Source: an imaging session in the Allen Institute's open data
# A visual flow that makes a mouse step, and how VIP interneurons in four areas divide the event

This mouse had no task and earned no reward, yet one stimulus took control of its legs. When a screenful of dots flowed from back to front, it stepped forward on 186 of the 239 trials that found it at rest. When the dots flowed the other way, it stepped once in 232.

The cells under the microscope were VIP interneurons, which are known for becoming active when a mouse moves. One might expect them all to report the step together. They did not. VIP cells in primary visual cortex answered every direction of flow, and answered more strongly when the mouse stepped. A third of those in the higher area AM singled out the provoking flow, even when no step followed. The areas also parted company over small stimuli, over strong gratings and in darkness. In this animal, VIP cells behaved as local populations whose shared movement signal could be overruled by what each piece of cortex was seeing.

## The circuit and the experiment

VIP cells, named for the vasoactive intestinal peptide they make, are inhibitory neurons that mainly inhibit other inhibitory neurons. Their chief targets are somatostatin cells, which restrain the excitatory pyramidal cells and inhibit VIP cells in return. When the VIP side wins this contest, pyramidal cells are released. Earlier work in primary visual cortex (V1) shows that locomotion favours the VIP side in darkness and with small stimuli, but boosts somatostatin cells with large ones (Dipoppa et al., 2018). Faint gratings also favour VIP cells, whereas high-contrast gratings favour somatostatin cells (Millman et al., 2020).

Here a five-month-old male mouse stood head-fixed on a wheel for 69 minutes in the Allen Institute's OpenScope programme. Calcium signals were imaged in four areas at once, 115 to 241 µm deep. There were 132 distinct active VIP cells: 31 in V1, 26 in the anteromedial area (AM), 40 in the anterolateral area (AL) and 35 in the rostrolateral area (RL). Forty-six appeared at two depths and count once.

Small gratings first mapped each cell's receptive field, the part of the screen that drives it. Two minutes each of one-second full-screen gratings, grey screen and black screen followed. Then came 2,024 one-second showings of bright moving dots, half a second apart. The dots filled the screen, or only a small central patch, or both with different directions. Usually all the dots, or 60% of them, moved together. Direction names assume the institute's usual screen layout.

Activity is given as the percentage change in fluorescence (ΔF/F), and ± marks a standard error across trials. Stray light from the screen confirmed that stimulus and imaging clocks agreed to within one imaging frame.

## 1. Back-to-front flow triggers a forward step

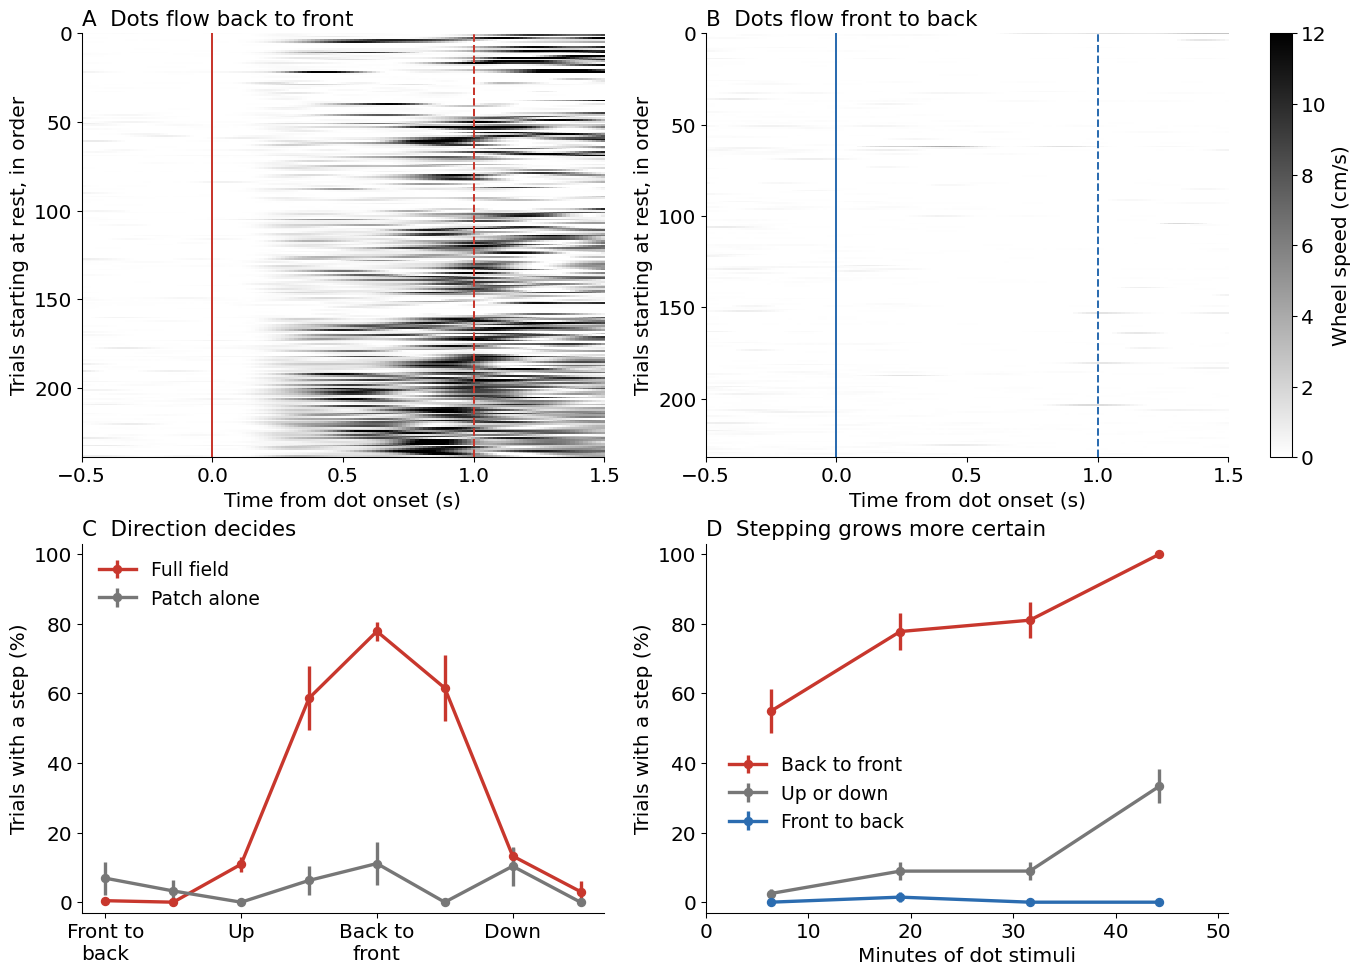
Panels A and B show wheel speed on every trial that began at rest, with the dots on between the vertical lines. A step here means that the wheel passed 3 cm/s within a second and a half. The typical one peaked at 10 cm/s and covered about 5.5 cm in two seconds.

Stepping was tuned to direction much as a visual neuron is (panel C). It followed 78% of back-to-front trials, 60% of the two neighbouring diagonals, 12% of vertical trials and 0.4% of front-to-back trials. Sliding the stimulus sequence against the behaviour never gave more than 29%. Stronger motion worked better: 86% when all dots agreed, against 70% when 60% did and 5 of 29 trials when none did. The patch alone was followed by a step on only 4.5% of trials.

A world that slides forward is what an animal sees when it is carried backward, and a forward step would correct for that. The likeliest explanation is therefore a reflex that holds position against wide-field motion. Escape from something overtaking the mouse is an alternative. Both are guesses, and nothing here shows that the step needs the cortex.

## 2. The step grows more certain while the signal in AM holds steady

Repetition did not wear the response out (panel D). In the first quarter of the 51 minutes of dots, back-to-front flow drew a step on 34 of 62 trials. In the last quarter it did so on all 56. The reaction grew stronger while its start barely changed. A first small push on the wheel came about 0.2 seconds after the dots appeared throughout, but the median time to reach 1 cm/s fell from 0.76 to 0.25 seconds. Vertical flow began to work too, rising from 2% to 33% of trials, but front-to-back flow produced no step in the last quarter's 63 trials.

VIP cells in AM, which signalled this flow most strongly, showed no matching growth. Their extra response to it was 5.4%, 5.2%, 7.5% and 5.9% in successive quarters. The change may therefore lie nearer the motor side, although these cells need not be on the path to the legs. Sensitisation, a shift in posture or growing restlessness could each be responsible.

## 3. AM signals the provoking flow without a step, and V1 does not

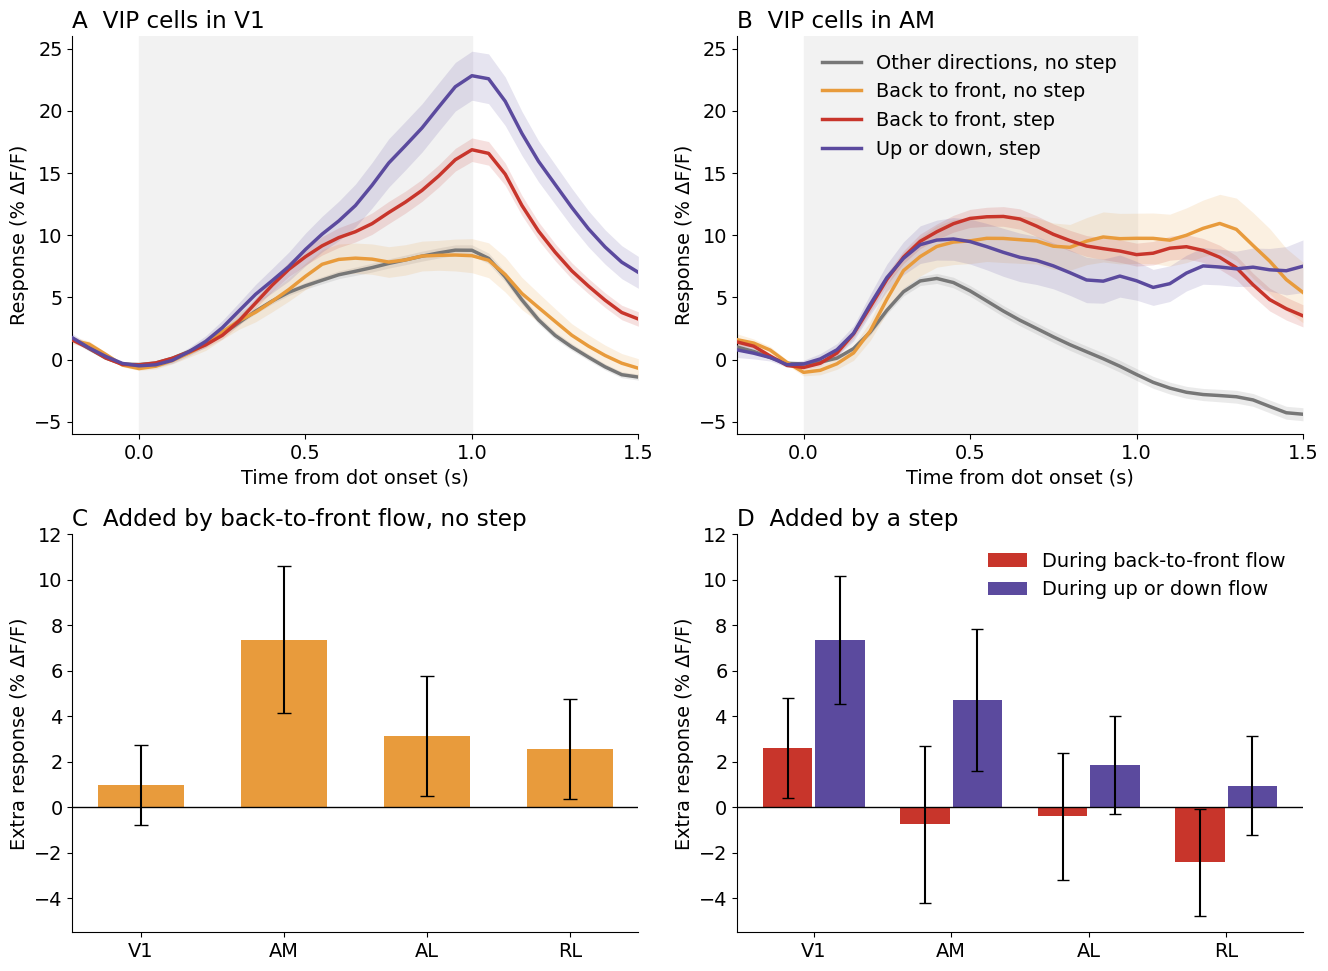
On 41 back-to-front trials, mostly early in the session, the wheel stayed nearly still, which partly separates seeing from doing. In the upper panels, grey shading marks the dots. The lower bars allow for time in the session and carry 95% confidence intervals.

VIP cells in AM answered other directions with a brief rise that peaked at 0.4 seconds and was gone before the dots ended. Back-to-front flow kept them active throughout, with or without a step. Without one, this direction added 7.3 ± 1.4% to the AM response. Nine of the 26 cells were reliably raised, and three supplied about 70% of the net rise. The flow added 3.1% in AL and 2.5% in RL, but only 0.9 ± 0.8% in V1.

The mouse was not indifferent on these trials. On 28 of the 41 it nudged the wheel, typically by less than a millimetre, and its pupil constricted less than half as much as it did to other directions. Still, the AM rise was as large on the 13 trials without a nudge, and it kept 6.8 of its 7.3 points after allowing for pupil size and eye movement.

V1 needed the step. Stepping added 7.3 ± 1.4% to its response during vertical flow, with 20 of 31 cells reliably raised, and 2.6 ± 1.1% during back-to-front flow. Much of this looked like an amplified visual response, since it fell when the dots ended and returned with the next full field. When the mouse was still, V1 cells leaned slightly toward front-to-back flow, by 2.0% over vertical. That is the direction they are known to favour with faint gratings (Millman et al., 2020). The V1 step effect and the AM flow effect both survived full subtraction of the glow from surrounding tissue.

AM was not purely visual, however. A step added nothing to its response to back-to-front flow, but added 4.7 ± 1.6% during vertical flow, chiefly in the same cells that preferred back-to-front. Either the provoking flow or a step was enough to keep these cells active.

Other work suggests a source for each signal. AM follows coherent dot motion more closely than other mouse visual areas do (Sit and Goard, 2020), so its VIP cells may inherit the flow signal from local excitatory neurons. They may equally report an urge to step, whether or not it is carried out. Cholinergic axons in visual cortex report locomotion but not visual stimuli (Yogesh and Keller, 2024), and could supply the boost in V1.

## 4. A small patch drives cells whose receptive fields lie elsewhere

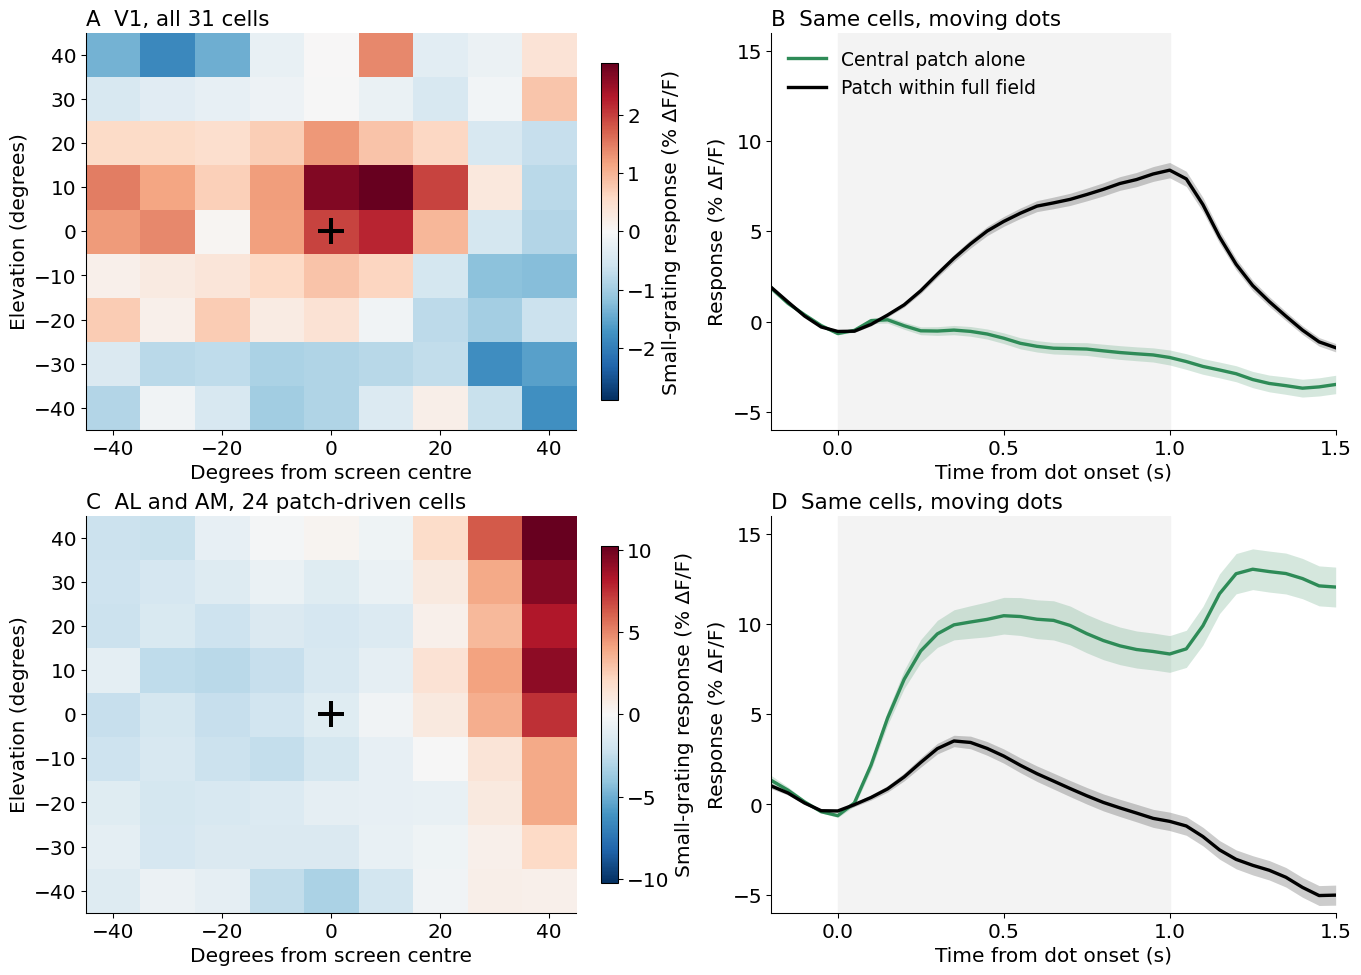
The maps on the left show where small gratings excited the cells, with a cross at the centre of the patch. The V1 population looked almost straight at it, and 14 of its 31 cells preferred gratings near that spot. VIP cells in V1 are reported to favour small stimuli, so the patch should have suited them. Yet in the still mouse it excited only 4 of the 31, while the full field of dots excited every one, by 6.2% on average. The slow decline in panel B is mostly the previous response fading. After another patch trial, the V1 response was flat.

The cells that answered the patch best were looking away from it. Seventeen cells in AL and seven in AM responded promptly, starting about 0.1 seconds after it appeared. Of these 24, 23 had a measurable receptive field. Every one peaked at least 40 degrees from the centre, at the edge of the mapped region, as did nearly all fields at these two sites. The lone patch raised their activity by 9.4%. The same patch within a full field, which did cover their receptive fields, gave a brief rise averaging only 1.1%. The contrast held on trials not used to pick the cells. Fourteen responded again when the patch vanished, and no cell in any area was reliably tuned to the lone patch's direction.

These cells seem to register that something has changed, with no regard for the patch's motion. One possible mechanism is long-range excitation that reaches VIP cells while their own region is dark and their somatostatin rivals are idle. A plainer one is scattered light. A bright patch on a black screen would cast a faint glow on distant retina, and VIP cells favour faint stimuli. The responses at both onset and offset, and the failure of central gratings on grey to excite this group, fit the glow well.

## 5. V1 cells sense opposed motion, but do not single it out

Although the patch did little in V1 by itself, it mattered once the surround was moving. V1 cells responded by 8.4% when centre and surround differed by 45 or 90 degrees, and by 12.4% when they were opposed. After allowing for each direction and for movement, 13 of the 31 V1 cells preferred the larger angles. None of the 101 cells in the other areas did. The effect appeared in both halves of the session. It was clear when all dots agreed and undetectable when 60% did. Most of it came from trials that found the mouse already moving, when opposed motion gave 21% against 13%. From rest the gap was slight, at 8.2% against 6.5%.

This would suit a circuit that releases pyramidal cells where an object moves against its background. One result counts against that reading: a uniform field, with no conflict at all, drove the same cells by 12.2% overall, as much as opposed motion. A guess is that two inputs add, one favouring uninterrupted flow and the other favouring opposition. V1 may stand alone here simply because its cells were the ones facing the patch.

## 6. Strong gratings shut the running signal out of V1, but not out of AM

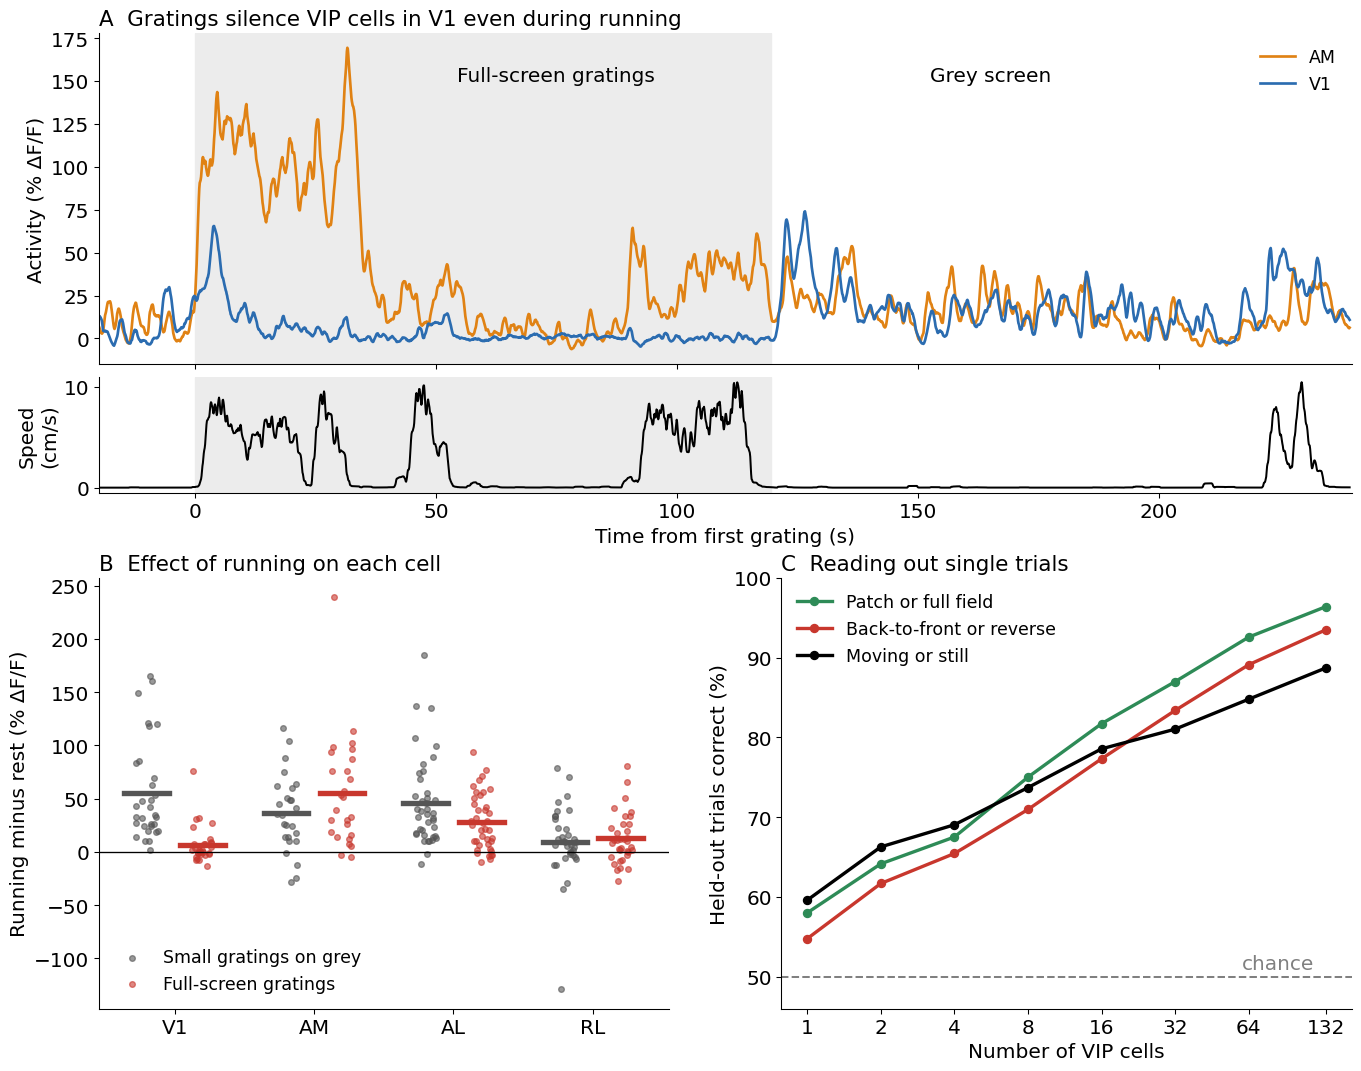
Sustained running was a far stronger drive than a single step. During receptive-field mapping, on a mostly grey screen, it raised 105 of the 132 cells and lowered 6, four of them in RL. The mean rise was 56% in V1, 46% in AL, 37% in AM and 10% in RL (panel B). Cells largely kept their ranking when the mouse later moved during the dots (rank correlation 0.72).

Full-screen, high-contrast gratings changed this in V1 (panel A). The mouse ran at nearly the same speed, 6.3 against 6.9 cm/s, but running now added only 7%. VIP cells in V1 were active for the first few seconds and then faded. During the last run of the block, their mean activity was zero. When the gratings ended they rebounded to 45% over the next nine seconds, with the wheel at rest.

AM was not silenced. Running during the gratings added 55% there, 28% in AL and 13% in RL. Much of this came from the first run, when the gratings were new. The two later runs added 21% in AM, about half its rise during mapping, against 8% in AL and 1% in V1.

The silence in V1 matches the known suppression of VIP cells by high contrast, probably through somatostatin cells. Here the suppression cancelled the drive from running while another area stayed active. The AM cells viewed the side of the screen, however, so the gratings may have covered less of their surround. The evidence is only four runs during mapping and three during gratings.

## 7. Most cells say little about a single trial, but a few in AM say a lot

The typical VIP cell was a poor witness (panel C). A randomly chosen cell told back-to-front from front-to-back flow on 55% of held-out trials, where chance is 50%. Sixteen cells reached 77%, 64 reached 89% and all 132 reached about 94%. Twenty-six AM cells scored 90%, against 76 to 78% for the same number from any other area. The best AM cell alone reached 86%, as good as dozens picked at random. Sixteen cells told patch from full field on 82% of trials, and it took 32 to tell a moving from a still mouse on 81%.

The wheel alone revealed the direction on 83% of trials, so part of the neural score may reflect behaviour. But with the mouse still and the provoking direction left out, the population identified the other three main directions on 63% of trials. Chance was 33%, and the eye and pupil gave 45%. The lone patch's direction could not be read at all, at 14% against a chance level of 12.5%. Most VIP cells thus carry a dilute account of wide-field motion, as expected if each pools many differently tuned neighbours. The few sharply selective ones may receive more specific input.

## 8. In darkness, V1 goes its own way

VIP cells kept fluctuating when the screen was black and the mouse was at rest, and they did so in local groups. Pairs within an area had a mean correlation of 0.24, against 0.07 between areas, much as on a grey screen. Within an area it fell from 0.30 for cells 30 to 100 µm apart to 0.19 beyond 250 µm. AM and AL stayed linked, at 0.18, but V1 was almost uncorrelated with all three higher areas, at between −0.02 and 0.03. On grey that link was about 0.10. With slow drift removed, the difference narrowed to 0.04 in darkness against 0.08 on grey.

Pairs that fluctuated together in darkness also varied together from one dot trial to the next. The two patterns correlated at about 0.5, where area membership alone would give 0.3. Similarity of stimulus preference matched the dark pattern more weakly, at about 0.2. Shared local input probably shapes both spontaneous activity and the variability of evoked responses. A single brain-wide arousal signal could not produce this arrangement by itself, though the estimates rest on under two minutes of darkness.

## What to take from one mouse

The firmest results are the stepping and its direction tuning, and the preference of V1 cells for the full field over the patch, each resting on hundreds of trials. The split between flow and step rests on fewer, and only the wheel and eye reported what the mouse did. Each area was sampled at one site, and the sites viewed different parts of the screen, so differences between areas may partly be differences between places in the visual field. Somatostatin and pyramidal cells were not recorded, so every mechanism above is an inference.

Within those limits, VIP cells in different areas marked different stages of one event. A subset in AM became active when the world slid forward, whether or not a step followed, while those in V1 gained their extra activity only when the animal stepped.

Sources: Dipoppa et al., Neuron 2018 (PMC5946730); Millman et al., eLife 2020 (PMC7591255); Sit and Goard, Nature Communications 2020 (PMC7366664); Yogesh and Keller, eLife 2024 (PMC11281783).

